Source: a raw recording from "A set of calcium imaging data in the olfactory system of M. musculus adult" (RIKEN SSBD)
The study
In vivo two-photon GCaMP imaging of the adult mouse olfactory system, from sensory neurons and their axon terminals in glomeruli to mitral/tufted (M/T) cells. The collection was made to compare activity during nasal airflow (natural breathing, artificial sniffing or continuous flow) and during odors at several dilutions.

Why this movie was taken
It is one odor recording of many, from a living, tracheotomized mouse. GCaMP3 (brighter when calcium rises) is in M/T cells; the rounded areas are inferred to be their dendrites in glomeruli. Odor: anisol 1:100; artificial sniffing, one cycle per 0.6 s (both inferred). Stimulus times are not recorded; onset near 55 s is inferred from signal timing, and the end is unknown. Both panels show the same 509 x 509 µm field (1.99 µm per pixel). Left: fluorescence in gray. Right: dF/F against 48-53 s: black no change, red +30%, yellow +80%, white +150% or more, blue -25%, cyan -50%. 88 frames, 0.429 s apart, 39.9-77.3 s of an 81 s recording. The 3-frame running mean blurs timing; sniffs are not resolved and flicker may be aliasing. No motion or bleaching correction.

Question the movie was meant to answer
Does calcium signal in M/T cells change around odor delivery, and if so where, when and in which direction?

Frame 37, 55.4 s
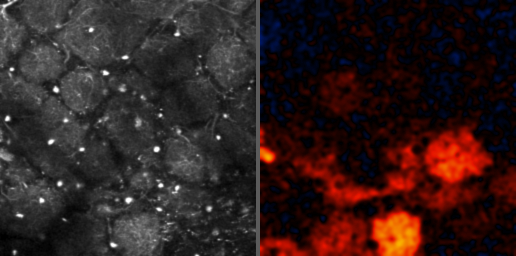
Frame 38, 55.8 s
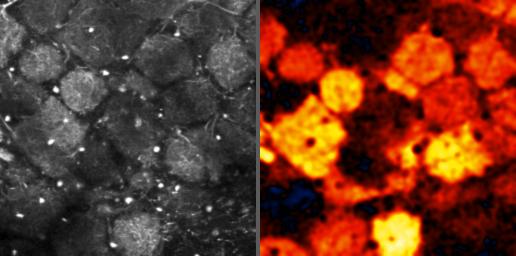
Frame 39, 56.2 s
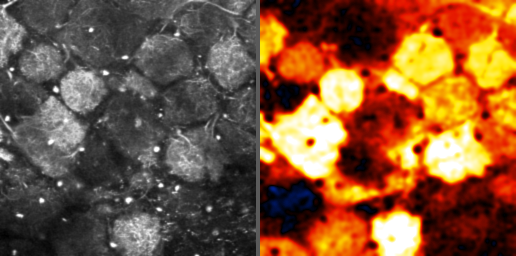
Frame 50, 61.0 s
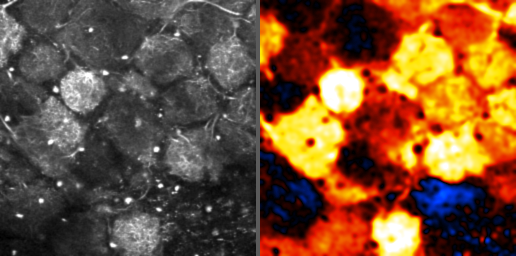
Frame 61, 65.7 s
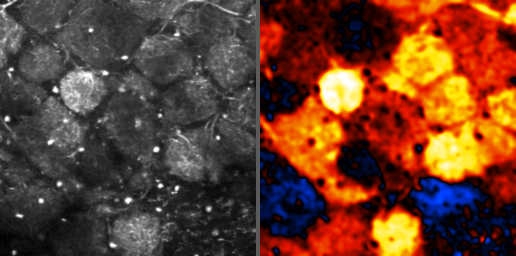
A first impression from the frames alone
One glomerulus goes from strong excitation to lasting suppression, starting its descent during the odor. Seen: M/T calcium falls from about 110% near 58 s to just under 20% at 67.4 s, then to about -9% at 68.7 s and -20% by 76 s, filling one sharp outline while the glomerulus to its left stays positive. The same glomerulus also dipped for seconds before odor. Inference: it may have ongoing airflow or spontaneous drive that is first overridden and then removed. Sensory adaptation, presynaptic inhibition or accumulating local inhibition could each do this. Per my earlier summary, it crossed below reference about 2 s before the switch in another trial, so offset is not the sole cause.

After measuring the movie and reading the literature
One odor-excited glomerulus ends quieter than before odor
In 3 of 3 trials in one mouse, the output-cell dendrites of one glomerulus brighten strongly to an odor, fade while the odor is apparently still on, and then stay about 30% dimmer than before the odor, with less of their usual flicker, until the clip ends; the cause is untested.

Mitral and tufted cells gather sensory input in glomeruli, many of which are active before any odor arrives. The first reader noticed one that anisol excites strongly and that ends darker than it began.

First, what cannot be settled. There is no sensory-terminal movie, airflow trace, drug, no-odor trial or second color channel, so the cause is untested. All evidence is one glomerulus in three trials of one mouse.

The observation holds in 3 of 3 trials. In the main movie the glomerulus rises to about +154%, declines steadily, is +24% at 67.4 s, -15% at 68.7 s and -30% at the end. The others end at -30% and -34%. The low fills the same pixels that had been excited. Neighbours differ, an unresponsive glomerulus is at +3 to +5%, and the measured drift has no effect when simulated. Running means, the excerpt and the choice of reference cannot create it, though the end of the clip hides recovery. It is the deepest case, not the only one: a left-edge glomerulus does the same more weakly in 3 of 3 trials.

That odor offset is not the sole cause is supported by the decline during odor in 3 of 3 trials. Actual undershoot before offset occurs in 1 of 3: in trial 1 the signal passes zero at 64.4 s and leaves its pre-odor range at 65.7 s, while other glomeruli first show offset at 67.0 s. In trials 2 and 3 it crosses at or after the common offset, with a steeper fall.

The low state is also quieter. Fluctuation shared by the two halves, which excludes shot noise, falls from 3.2-3.8% to 0.7-1.4%. This happens in 12 of 12 glomerulus-trials that end below 90% of baseline, but also in 5 of 9 that end near baseline, so it is not a signature of suppression. The pre-odor dip is an ordinary fluctuation and is not evidence for airflow drive.

Loss of excitatory input is slightly favoured because published imaging found suppression of these cells nearly always accompanied by less glutamate (PMC8059884). Inhibition within the bulb is a close rival (PMC8474650). A general after-effect of strong activity is less likely, because more strongly excited glomeruli undershoot less. A change of airflow is not excluded.

The nearest paper opened, PMC13066794, already describes suppression of odor-excited mouse glomeruli after odor; biphasic responses are also known (26 of 748 pairs, PMC8059884). What remains is a clean repeat of a known kind, starting during a long odor. The likely source paper could not be read and may plot this trace.

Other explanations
1. Inhibition inside the bulb (GABA-B presynaptic, periglomerular, lateral): about 0.35, untested. For: (195,195) is suppressed from about 57 s while others are excited, and LL(35,203) sinks slowly after offset; output can decline while sensory input stays stable (PMC8474650). Against: nothing isolates it here.

2. After-hyperpolarization of M/T cells, or pH quenching of GCaMP3 after strong activity: about 0.1. Against: more strongly excited glomeruli undershoot less (+284% ends at -7%, +260% at +15%, +251% at -3%); peak and late level not correlated (Spearman 0.40, p=0.20, n=12). A cell-type-specific version is not excluded.

3. Airflow changed or stopped after odor: about 0.1. For: it could silence airflow-driven glomeruli selectively and reduce fluctuations in several glomeruli, as seen. Against: trial 1 is already below its pre-odor range about 1.3 s before offset, and (195,195) is low throughout odor. No airflow trace.

4. Motion, focus, bleaching, vessel absorption: under 0.05. A very local vessel effect is unlikely given the exact match to the excited outline, but there is no second channel.

5. High reference period: under 0.02.

6. Processing: the 3-frame running mean blurs timing by about 0.4 s and lowers all fast fluctuation equally before and after; it cannot make a 9 s low. The excerpt ends at 77.3 s, so recovery is unseen. The fixed dF/F reference affects size, not sign.

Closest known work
NEAREST, opened: PMC13066794: mouse M/T dendrites in glomeruli, two-photon GCaMP6f, 5 s odors; discusses suppression of ON responders in the OFF period and long-lasting anticorrelated post-odor states. Same: excited M/T glomeruli go low after odor. Left as new here: a single-glomerulus case under artificial sniffing (inferred), with the decline starting during a roughly 12 s odor, and lower shared fluctuation in the low state; neither was in the passages read.

PMC8059884 (opened): glutamate onto M/T dendrites; biphasic responses in 26 of 748 glomerulus-odor pairs (3.5%); adaptation common; M/T suppression nearly always with lower glutamate. Same response class; shorter odors (2-4 s); lasting state after offset not in the passages read.

PMC8474650 (opened): output declines on repeated odor with stable input. Differs: repeated pulses; undershoot below baseline not in the passages read.

PMC13116878 (opened): glomerulus-specific basal activity, partly airflow-driven, with ongoing calcium fluctuations in active glomeruli; no post-odor undershoot in the passages read.

PMC11908152 (opened): excited and suppressed M/T glomeruli across concentration; this sequence not in the passages read.

PMC6597857 (opened): inhalation-linked suppression, detectability depends on baseline activity.

PMC3610170 (opened): habituation of M/T responses. PMC4585128 (opened; abstract): habituation after 30 s odor attributed to reduced peripheral input.

Patterson 2013 (PMC3761593) could not be opened.

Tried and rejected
Registration, saturation, duplicate frames: no artefact. Other references: no change. Detrended SDs on unequal windows replaced by lag-3 differences with equal-length pre-odor windows, then by covariance of the two halves to exclude shot noise. My first reading, that quieting marks the suppressed state, was narrowed: across 12 glomeruli the shared-fluctuation ratio follows the late level (Spearman 0.90), but some at baseline also quiet, and part of this may be ordinary scaling of fluctuation with brightness. The small (195,195) region gives negative half-covariances in 2 of 3 trials after odor and weak ones before, so its ratios are noise-limited. The 'unresponsive' control had little biological fluctuation to lose, so it tests optics, not biology. Claim that trial 1 crosses about 3 s before offset was narrowed to 2.6 s for zero and 1.3 s for leaving the pre-odor range (a check crashed before printing this). Later crossing from trial 1 to 3: n=3, not interpreted. Aliased sniffing as the source of pre-odor fluctuation: power mainly below 0.3 Hz, though the running mean would hide an alias near 0.67 Hz (a check and inference). Dependence of late level on peak or F0: not significant.

